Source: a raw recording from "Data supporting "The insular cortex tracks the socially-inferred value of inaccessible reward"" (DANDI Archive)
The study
Male mice learned that a cue predicts a chocolate milkshake. On separate days the cue came with the reward out of their reach while three, one or no other mice could get it; each session was followed by innocuous and painful stimuli. The authors ask how the insula represents a reward only others can reach, and whether exclusion changes responses to pain.

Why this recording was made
It is one of many sessions, not chosen for what it shows. This is a one-mouse exclusion session: one other mouse can get the reward. The subject is awake wild-type C57BL/6J male Cage19-M2, intermediate social rank. A one-photon miniscope images GCaMP7f (brighter when neurons are active) in anterior insular cortex through a GRIN lens. Left: fluorescence. Right: same field, dF/F against each pixel's 25th percentile in the clip, black -7.0% to white +95.9%. The clip lasts 59.7 s (200 frames, about 0.3 s apart, each averaging 3 raw frames), from 30.2 min into a 54 min recording. Cue times and scale are not given. The stored movie was motion-corrected and apparently spatially filtered: dF/F is only relative, and dark halos around active cells may be artefacts.
Question for the movie: which parts of the field change in brightness during this minute, when, and do they change together or separately?

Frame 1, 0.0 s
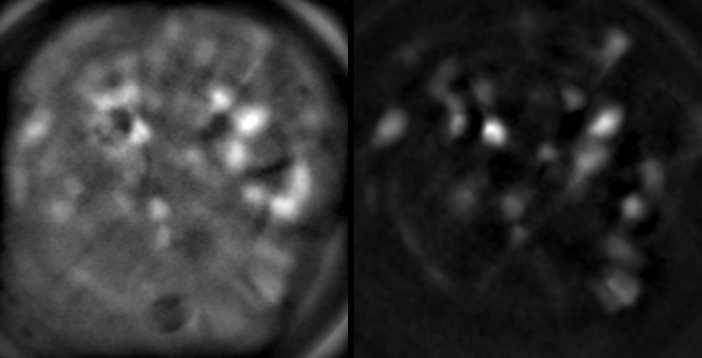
Neurons of the anterior insular cortex are being filmed in an awake mouse. This region is known to combine taste, visceral, pain and social signals, and the session asks how it represents a milkshake that only one other mouse can reach. When a neuron fires, calcium enters through voltage-gated channels and GCaMP7f brightens within a fraction of a second. It then dims over roughly a second or more as calcium is pumped out and unbinds, so each flash reports a burst of spikes rather than single ones. Background says nothing of cell type, but most labelled cells are probably excitatory pyramidal neurons.

The network is already active as the clip opens. About a dozen compact, soma-like spots stand above their own low level, strongest in one cell left of centre and an elongated one right of centre, while most of the field stays near baseline. This is a sparse but simultaneous set of active cells, caught mid-response, so their onsets and order are unknown. A faint tail runs from one spot near the upper edge, possibly a dendrite. Some bright cells in the raw image show little dF/F, which suggests steady brightness from high expression or sustained calcium. Without cue times, I cannot tie this activity to the reward.

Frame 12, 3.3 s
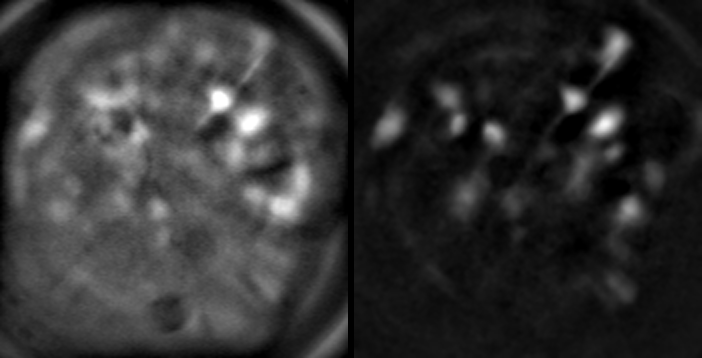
The active set is being reshuffled, with individual neurons moving in different directions. The triangular cell above the elongated one and the upper-edge cell with the tail brighten together, steadily over about 3 s. GCaMP7f can rise much faster than this, so the ramp probably reflects continued or accelerating firing rather than one burst. Meanwhile the strongest cell left of centre fades, mostly in the first second or so, and several patches to the lower right decline more gradually, as expected when firing slackens and calcium is cleared, while the compact lower-right cell edges up. The elongated cell stays high, probably through sustained spiking. A small neuron beside it flashes by 0.6 s, more than halves over the next 1.5 s and flashes again by 3.3 s, so this indicator can fade quickly when a burst ends.

The tail now reaches toward the triangular cell, and a thin line continues beyond that cell. A calcium-filled neurite is possible, but the tail points along the lens radius, as off-axis blur of the upper-edge soma also would. The two bright bodies could be neighbouring neurons or parts of one cell, so their shared rise does not establish synchrony between two neurons. Opposite changes among neighbours argue against a global focus or illumination shift.

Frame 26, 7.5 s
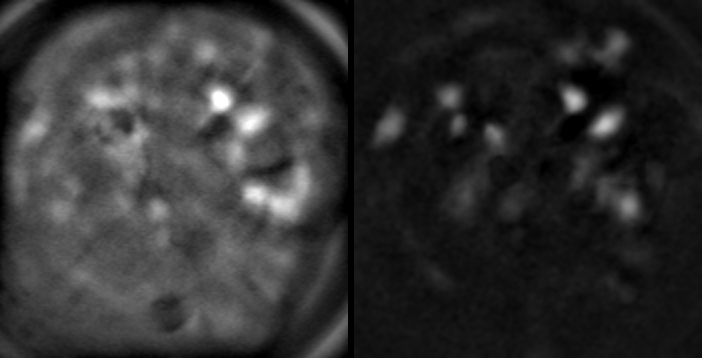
The insular ensemble is mostly winding down, with several far-apart cells fading along similar courses, and a little new recruitment. The upper-edge neuron dims over about 4 s and its tail disappears with it, while the triangular cell stays bright, peaking around 5 s and falling only slightly. This split weakens the idea that both bodies belong to one cell. The tail goes with the upper-edge neuron, as either its neurite or its off-axis blur, and the short process below the triangular cell, which outlasts that tail, probably belongs to the triangular one.

The elongated cell holds until about 5 s and then eases down slowly; its small neighbour is almost gone by 6 to 7 s. Declines as gradual as the elongated cell's outlast the decay expected after a single burst, so firing probably tapers rather than stops. From about 5 to 7 s, faint signals emerge beside the upper-edge cell and next to the lower-right cell, where the raw fluorescence also rises, and the lower-right cell itself begins to climb. These late risers, amid fading neighbours, suggest separately timed inputs rather than a shared network-wide shutdown.

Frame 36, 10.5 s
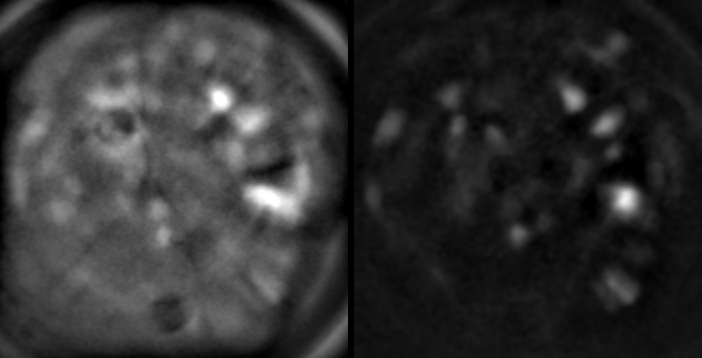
The insular ensemble has moved into a new phase: a different set of cells is recruited one after another while the earlier ones fade. The lower-right signal, nearly level until about 6.5 s, climbs throughout the 3 s to become the strongest response, so firing there probably continues or accelerates. Its bright centre lies almost half a cell width from the weaker signal present at the opening, whose far side barely changes, so a second, overlapping neuron has probably taken the lead. The dark surround deepens with it, probably a filtering halo rather than inhibition of neighbours; this may also hide the faint signal beside it.

The small neighbour of the elongated cell lights again by 8.1 s, holds, then weakens by 10.5 s, its third separate bout. A broad, streaked patch near the lower-right margin, already active at the opening, returns over about 1.5 s, then levels off and dims slightly; it could be blurred neurites or a deeper cell. A compact lower-central cell joins at 9.0 s and keeps brightening. Meanwhile the triangular and elongated cells decline. The staggered onsets favour cell-specific drive over one shared trigger, though a common event with varied delays remains possible.

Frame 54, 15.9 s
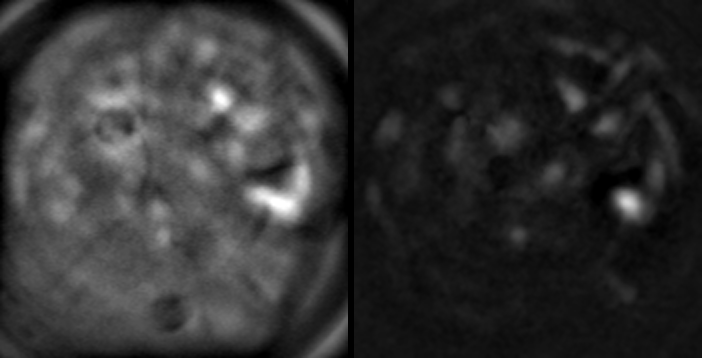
The insular network is handing activity on again: cells that led the last phase taper, and new ones join mid-field. The lower-right neuron peaks near 11.4 s, then eases but stays dominant, so its firing probably continues. From about 14 s its weaker companion, the overlapping cell active at the opening, brightens as the leader holds, which draws the combined signal sideways. The patch near the lower-right margin fades over about 4 s, and the lower-central cell also weakens. The elongated cell's small neighbour brightens again by 12.3 s, then is almost gone by 15 s.

A central neuron begins to rise at about 13 s and sharpens from a diffuse glow into a compact spot by 15 s, also visible in raw fluorescence. A broad mid-field patch appears just after it starts, between 13.2 and 14.1 s, probably an out-of-focus cell or a cluster of neurites. Their close onsets could reflect shared input, but one pairing cannot show it.

Streaks grow along the upper and right margins while the upper-edge body dims. The straight one lies beside the old tail rather than on it, so it probably comes from another cell. The field holds still to a few percent of a cell width, so these are probably real calcium signals, but their radial or rim-parallel shapes may be stretched by the lens, which is strongly astigmatic off axis in similar GRIN optics [PMC12048154].

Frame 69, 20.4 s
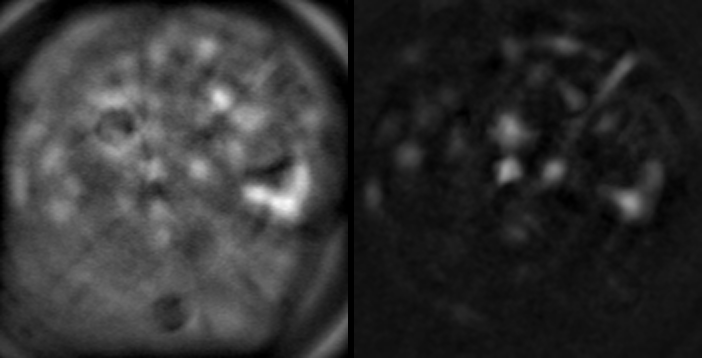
The insular ensemble shifts its peak activity to mid-field neurons, recruited in two steps. The broad mid-field patch barely changes until 16.8 s, then brightens sharply into a compact body by 18.0 s. That favours a soma firing a burst over my cluster of neurites, and its slow fade afterwards fits calcium clearance with some continued spiking. The central neuron dims during that rise, weakening the shared-input idea. It then recovers by 19.8 s, just as a new cell appears below the mid-field one, and both strengthen by 20.4 s. Common drive is possible, but this is one coincidence.

At the lower right the companion cell peaks near 16.5 s and then falls with its stronger partner, as a lobe emerges beside them and the dark surround fills in, as a filtering halo would; the lobe may be a further neighbouring cell. The triangular and elongated cells keep fading, while a cell on the left joins by 17.4 s and persists. A straight streak fades, then returns at 20.4 s, pointing toward the central neuron. Its timing does not consistently match that cell's, and because it lies exactly along the lens radius it could be a neurite or an off-axis cell drawn out by the lens.

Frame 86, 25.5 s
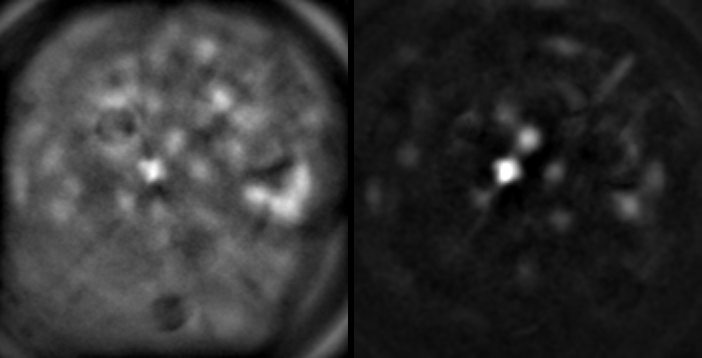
The insular network is concentrating its strongest activity in one neuron while its neighbours diverge. The newcomer below the mid-field cell climbs until about 24 s, also in raw fluorescence, then slips by only about a tenth by 25.5 s. GCaMP7f would dim faster after one burst, so spiking probably continues; dF/F sits at the display ceiling, which hides both the peak and the start of this decline. The central neuron, which strengthened with it at 20.4 s, instead declines after about 21 s, so their shared drive now looks brief or coincidental.

The mid-field patch elongates at 21.3 s, then fades, while a shoulder beside it becomes a separate compact cell by 23.7 s and keeps brightening. That patch therefore probably mixed signals from overlapping neurons with separate timing. A faint spot joins next to the dominant cell by 22.2 s, and a thin line extends beyond it by 24.6 s, perhaps a neurite. The left cell fades. The straight streak dims, rebounds at 23.7 s and dims again while the central neuron falls, making it unlikely to be that cell's process.

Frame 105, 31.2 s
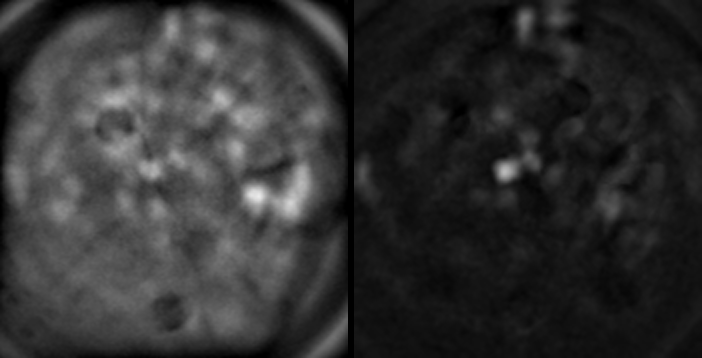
The insular ensemble is quieting in its mid-field core while activity appears at the upper rim. The dominant cell, though held at the display ceiling until about 26 s, is down by a fifth in raw fluorescence by 27 s and falls to about half its peak by 31.2 s. That is too gradual for one burst's decay, so firing probably tapers. Its compact neighbour turns down later, after 25.5 s, but fades faster and is faint by 30 s. The line beyond the dominant cell is gone by 28 s, consistent with a neurite losing calcium as its soma does. The straight streak vanishes much sooner, further separating it from these cells.

From 28.2 s, two adjacent upper-rim spots stand out; the stronger climbs for about 2 s to a peak near 30 s and then eases, brightening in the raw image too, while its neighbour builds more slowly. A small spot also joins between the dominant cell and its neighbour by 29.4 s and strengthens, a left cell flares near 28.5 s, and at the lower right a separate inner site brightens as the old one fades, so the signal there changes place because a different cell is active. These are probably newly recruited neurons. Their different time courses are weak evidence of shared input.

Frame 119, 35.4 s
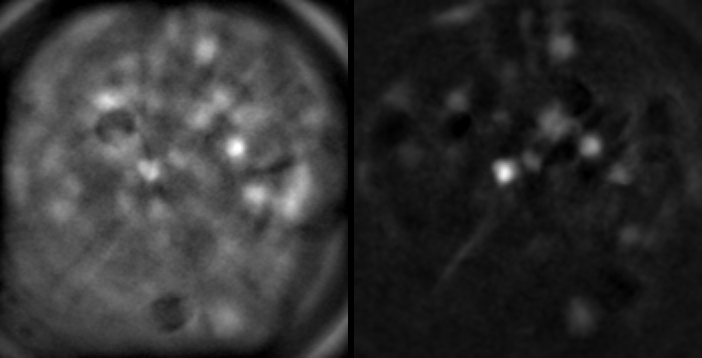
The insular ensemble re-expands from its quiet phase, as a rekindled neuron is joined by others across the field. The dominant mid-field cell hardly changes until 32.7 s, then jumps by 33.3 s and stays high, so its earlier taper was a lull between bouts. A fresh burst followed by continued spiking probably explains this.

A compact neuron to its right appears by 32.7 s and climbs steadily, also in raw fluorescence. Cells near the lower margin and beside the left vessel shadow join around 33.3 s, and a broad mid-field patch starts at the same moment and keeps building; an upper cell follows by 34.8 s. These onsets cluster within about 2 s, making a common drive with varied delays more plausible, though the upper-rim spots fade meanwhile.

A thin process directed near the dominant cell emerges by 33.9 s and strengthens as that soma plateaus. It may be its neurite, but its path misses the centre of that soma by nearly half a cell width, so a crossing fibre is possible.

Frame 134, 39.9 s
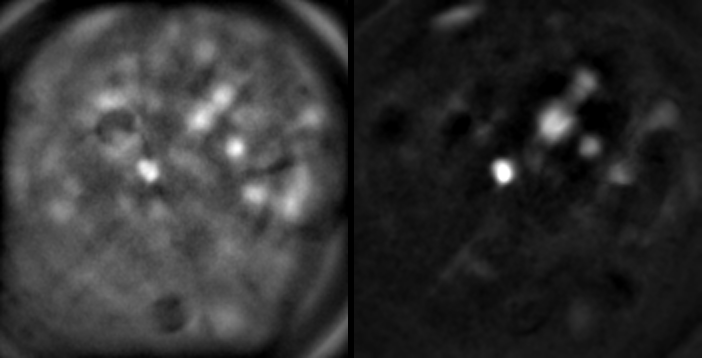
The insular ensemble narrows to a few mid-field neurons that surge while most of the recently recruited cells drop out. The broad mid-field patch dims slightly until 36.9 s, then climbs for 3 s into a bright, compact body, so firing probably accelerates in a soma there. A neighbour toward the upper rim leads it slightly, rising from about 36.6 s and levelling off after 39 s. The dominant cell steps up between 36.9 and 37.8 s to the display ceiling, peaks near 39 s in raw fluorescence and is already easing by 39.9 s. These close onsets make shared input plausible, although light from the two touching bodies may overlap.

The upper cell and the dominant cell's small neighbour fade by about 38 s, and the lower-margin and left-vessel cells follow more slowly, so the earlier recruitment was brief. The compact right-hand neuron weakens late, perhaps exaggerated by the pair's deepening filtering halo. The thin process dips near 36.6 s and returns by about 38 s as the dominant soma steps up, but it was absent during that soma's equally strong bout near 24 s, so its assignment to that cell stays weak. A diffuse patch near the right rim appears from 39 s, also in raw fluorescence, perhaps another recruited neuron.

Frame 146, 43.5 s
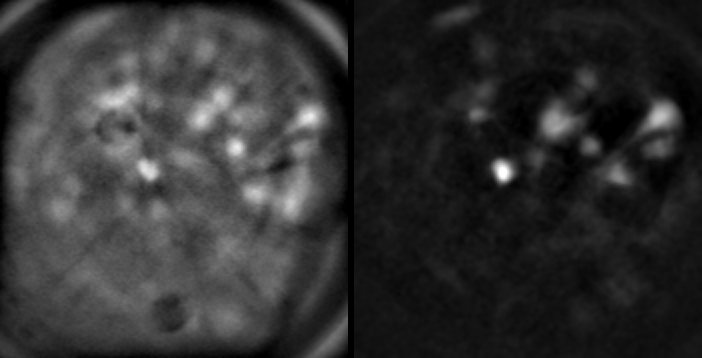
The insular ensemble shifts its activity toward the right rim as the mid-field pair winds down. The diffuse rim patch climbs throughout most of the interval and sharpens into a compact body, also in raw fluorescence, supporting a recruited neuron whose firing continues or accelerates. From about 41.7 s a tapering process stands out, joined to this body and pointing toward mid-field. It strengthens with the soma, so it may be that cell's dendrite, carrying calcium from back-propagating spikes or synaptic input; but it runs close to the lens radius, so off-axis blur of the soma could draw the same taper.

The broad mid-field neuron peaks near 41 s and then fades, while its upper neighbour is already dimming, so their shared rise does not extend to a shared decline. The dominant cell also declines, by roughly 30% from its 39 s peak in raw fluorescence, although it still looks near the display ceiling. A second rim cell emerges by 42.9 s. Beside the left vessel shadow a neuron rises from about 42 s; it lies about one cell width from the one that flickered there at 33 s, so this is a new recruit rather than a return. A common drive is possible, but the onsets are spread over several seconds.

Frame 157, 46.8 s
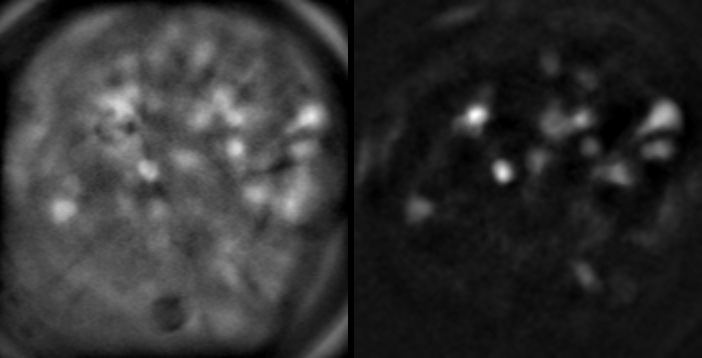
The insular ensemble hands activity from mid-field and the right rim toward its left side. The left-vessel cell climbs throughout, slowly at first and steeply after about 45.5 s, and the raw image brightens there too, so its firing probably accelerates; it is still rising at 46.8 s. A curved tail stands out from it by about 45 s, and its outer part weakens by 46.8 s although the soma keeps climbing. That mismatch argues against a simple dendrite of this cell; the inner part coincides with a neighbouring cell that was active at the opening. Faint streaks at the left rim follow its curve and may be cells or fibres stretched by the lens.

The broad mid-field neuron keeps fading while a shoulder beside it sharpens into a separate cell by 45.6 s, so these neighbours are independently timed. An upper cell flares by 44.7 s and then dims, and a cell just right of the dominant one peaks near 45.6 s. A lower cell joins at 45.6 s and a far-left one at 46.2 s, the latter clear in raw fluorescence. These staggered onsets favour separate drives. The right-rim soma fades only modestly while its process shortens, weakening my dendrite assignment. The dominant cell dims steadily, to about half its 39 s raw peak, so its second bout is tapering.

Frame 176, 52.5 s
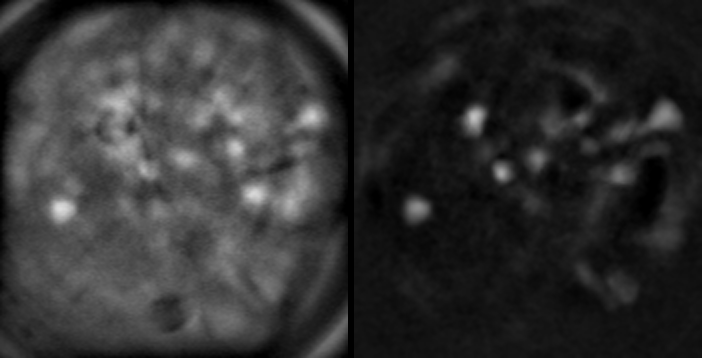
The insular ensemble passes its peak on the left while one lower-right patch rekindles and a cell beside the dominant one brightens again. The left-vessel and far-left cells, which started about 4 s apart, both peak near 48.5 s and then decline together over 4 s, the left-vessel cell by about a third and the far-left one by about a quarter. Their shared turning point makes a common influence plausible, though one coincidence cannot show it. The dominant mid-field cell dims throughout, too slowly for one burst's decay, so its firing probably tapers.

The lower-right patch appears abruptly between 48.6 and 49.8 s, also in raw fluorescence, and then fades gradually, as calcium clearance after a burst would produce. It lies where a streaked patch was active at the opening and near 9.6 s, so the same source probably fires repeatedly. The cell beside the dominant one, a different neuron from the central one of 15 to 25 s, dims until about 50.4 s, then rebrightens through 52.5 s as its neighbour falls, favouring separate drive.

Inside the right rim, a compact body switches on between 51.6 and 52.5 s, just beside the earlier process while the rim soma keeps dimming. It is probably a separate neuron rather than a returning dendrite. An upper arc and dark zones develop from about 49.8 s. The dark centre inside the arc is the site of the triangular cell, now below its own baseline; since a quarter of every site's frames lie below that baseline by definition, the darkness shows quiet cells, not inhibition.

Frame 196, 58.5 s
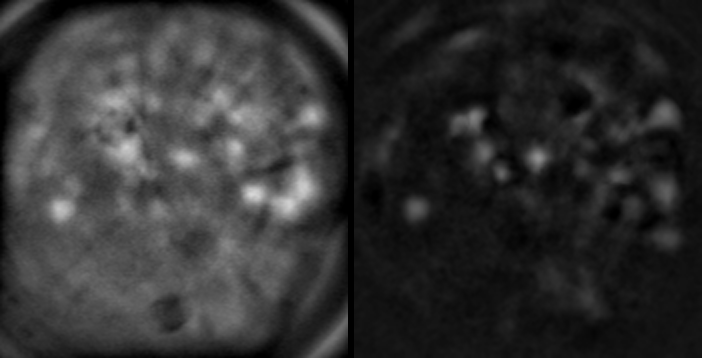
The insular ensemble is tapering overall, while a few neurons re-enter one by one. The left-vessel, far-left and right-rim cells dim gradually, too slowly for one burst's decay, and the lower-right patch is almost gone by 56.4 s. The body that switched on inside the right rim peaks near 53.1 s and fades. Between the left-vessel and central cells, a neuron builds to a clear spot by 54.6 s, peaks near 56.7 s and nearly holds, and the raw image brightens there too. The central pair swaps rank: the long-dominant cell fades steadily while its neighbour dips until about 55 s, then climbs to become the stronger by 58.5 s, probably through renewed firing.

Below the right rim, the dark zone shrinks from 54.6 s and bright bodies replace it by 58.5 s, with clear raw brightening. At least part of that darkness was therefore cells sitting quietly below their own baseline, now firing again. Streaks along the left and upper rims follow its curve and are probably faint signals stretched by the lens, because the field itself scarcely moves. Across the minute, onsets are mostly staggered from cell to cell, but widely spaced cells that were active at the opening faded together, so a slow shared influence remains possible.

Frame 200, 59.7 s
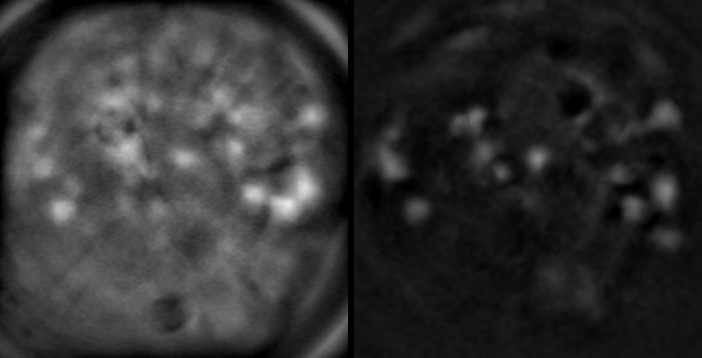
The insular ensemble ends the clip by recruiting again at opposite sides of the field while its mid-field neurons hold nearly steady. At the left rim, a compact body grows out of the faint streak from about 58.8 s and is still climbing at 59.7 s, with a distinct new spot in raw fluorescence. This is probably a neuron beginning to fire; the narrow streak above it may be a neurite or a neighbouring signal stretched by the lens. The adjacent far-left cell barely changes, arguing against a local brightness shift.

Below the right rim, two neighbouring bodies keep strengthening over the same second, the inner one most clearly by 59.1 s. The inner body sits where the weaker lower-right companion was active at the opening and near 16.5 s, not at the centre of the cell that led at 11 s, so that companion has probably begun firing again. The overlap with the left-rim rise could reflect a common input, but the right-hand bodies started earlier and the clip ends before any peak, so shared drive remains unproven.

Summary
Neurons of the anterior insular cortex stay active all minute through a sparse, changing set of cells, while most of the field stays near baseline. Each GCaMP7f rise reports calcium entering during spiking. The sites typically rise from half to full height in about 2 s but take about 5 s to fall by half. The quickest halve in about 2 s, and this indicator halves in about 0.3 s after visual stimulation in other work [PMC10060165], so the slow falls probably reflect firing that tapers, though calcium clearance after strong bursts may contribute.

At 0 s about a dozen cells are already active. Most fade over the first 15 s, many far-apart ones together, and one lower-right neuron climbs to dominate from about 10 to 16 s. Activity then shifts to mid-field, where one neuron leads from about 21 s. The ensemble is quietest near 31-33 s. Mid-field neurons surge again at 33-40 s, followed by the right rim at 40-45 s and left-side cells at 45-49 s. Most of these taper, a cell beside the dominant one rekindles, and by 59.7 s cells below the right rim and at the left rim are rising. Without cue times, none of this can be tied to the reward.

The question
Compact, soma-like spots switch on mostly separately. At 0.0 s signals are spread across the field. The lower-right neurons lead at 15.9 s, the mid-field cell and upper rim stand out at 31.2 s, the left-vessel, mid-field and right-rim cells at 46.8 s, and left, central and right cells at 59.7 s. Onsets cluster in time, for example near 33 s and 37 s, no more than independently timed cells would. Slow levels are less independent: widely spaced cells share nearly parallel time courses more often than chance shifts of the same traces produce, mainly in the opening group that fades together. The left-vessel and far-left cells also peak together near 48.5 s.

The movie answers clearly that changes are local and mostly staggered, but only partly which cells are coupled. Overlapping light, filtering halos and the display ceiling limit that; movement of the field is too small to matter. Tails and streaks near the rim run along or across the lens radius, so many may be stretched by the lens rather than neurites. It does not show how the insula represents reward: a tone-only clip from the same mouse shows similar turnover and bouts as long.

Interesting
1. The mid-field neuron stays active from about 21 to 50 s in two bouts, peaking near 24 and 39 s, each followed by a gradual fall. It could be receiving slow, repeated drive that holds an internal state. I am moderately confident of prolonged activity, but not of its meaning. Test: spike inference from unsaturated, demixed traces, aligned to cues and behaviour, then electrophysiology.

2. The lower-right site is at least two overlapping neurons. The one that leads at 11 s stays quiet afterwards, while its weaker companion is active at the opening, flares near 16.5 s and rises again by 59.7 s. Neighbours sharing input could still be recruited separately. I am fairly confident of two sources. Darkness there between bouts means only a level below the cell's own baseline, so inhibition is not shown. Test: demix footprints in raw data and image interneurons alongside.

3. The opening group fades in parallel across the field. A shared slow signal, such as arousal or the end of an earlier event, could do this, or many cells could simply decay alike. I am confident of the parallel fall, but not of its cause, since the clip begins mid-response. Test: look at the preceding seconds, align to cues and movement, and compare across trials with time-shifted traces.

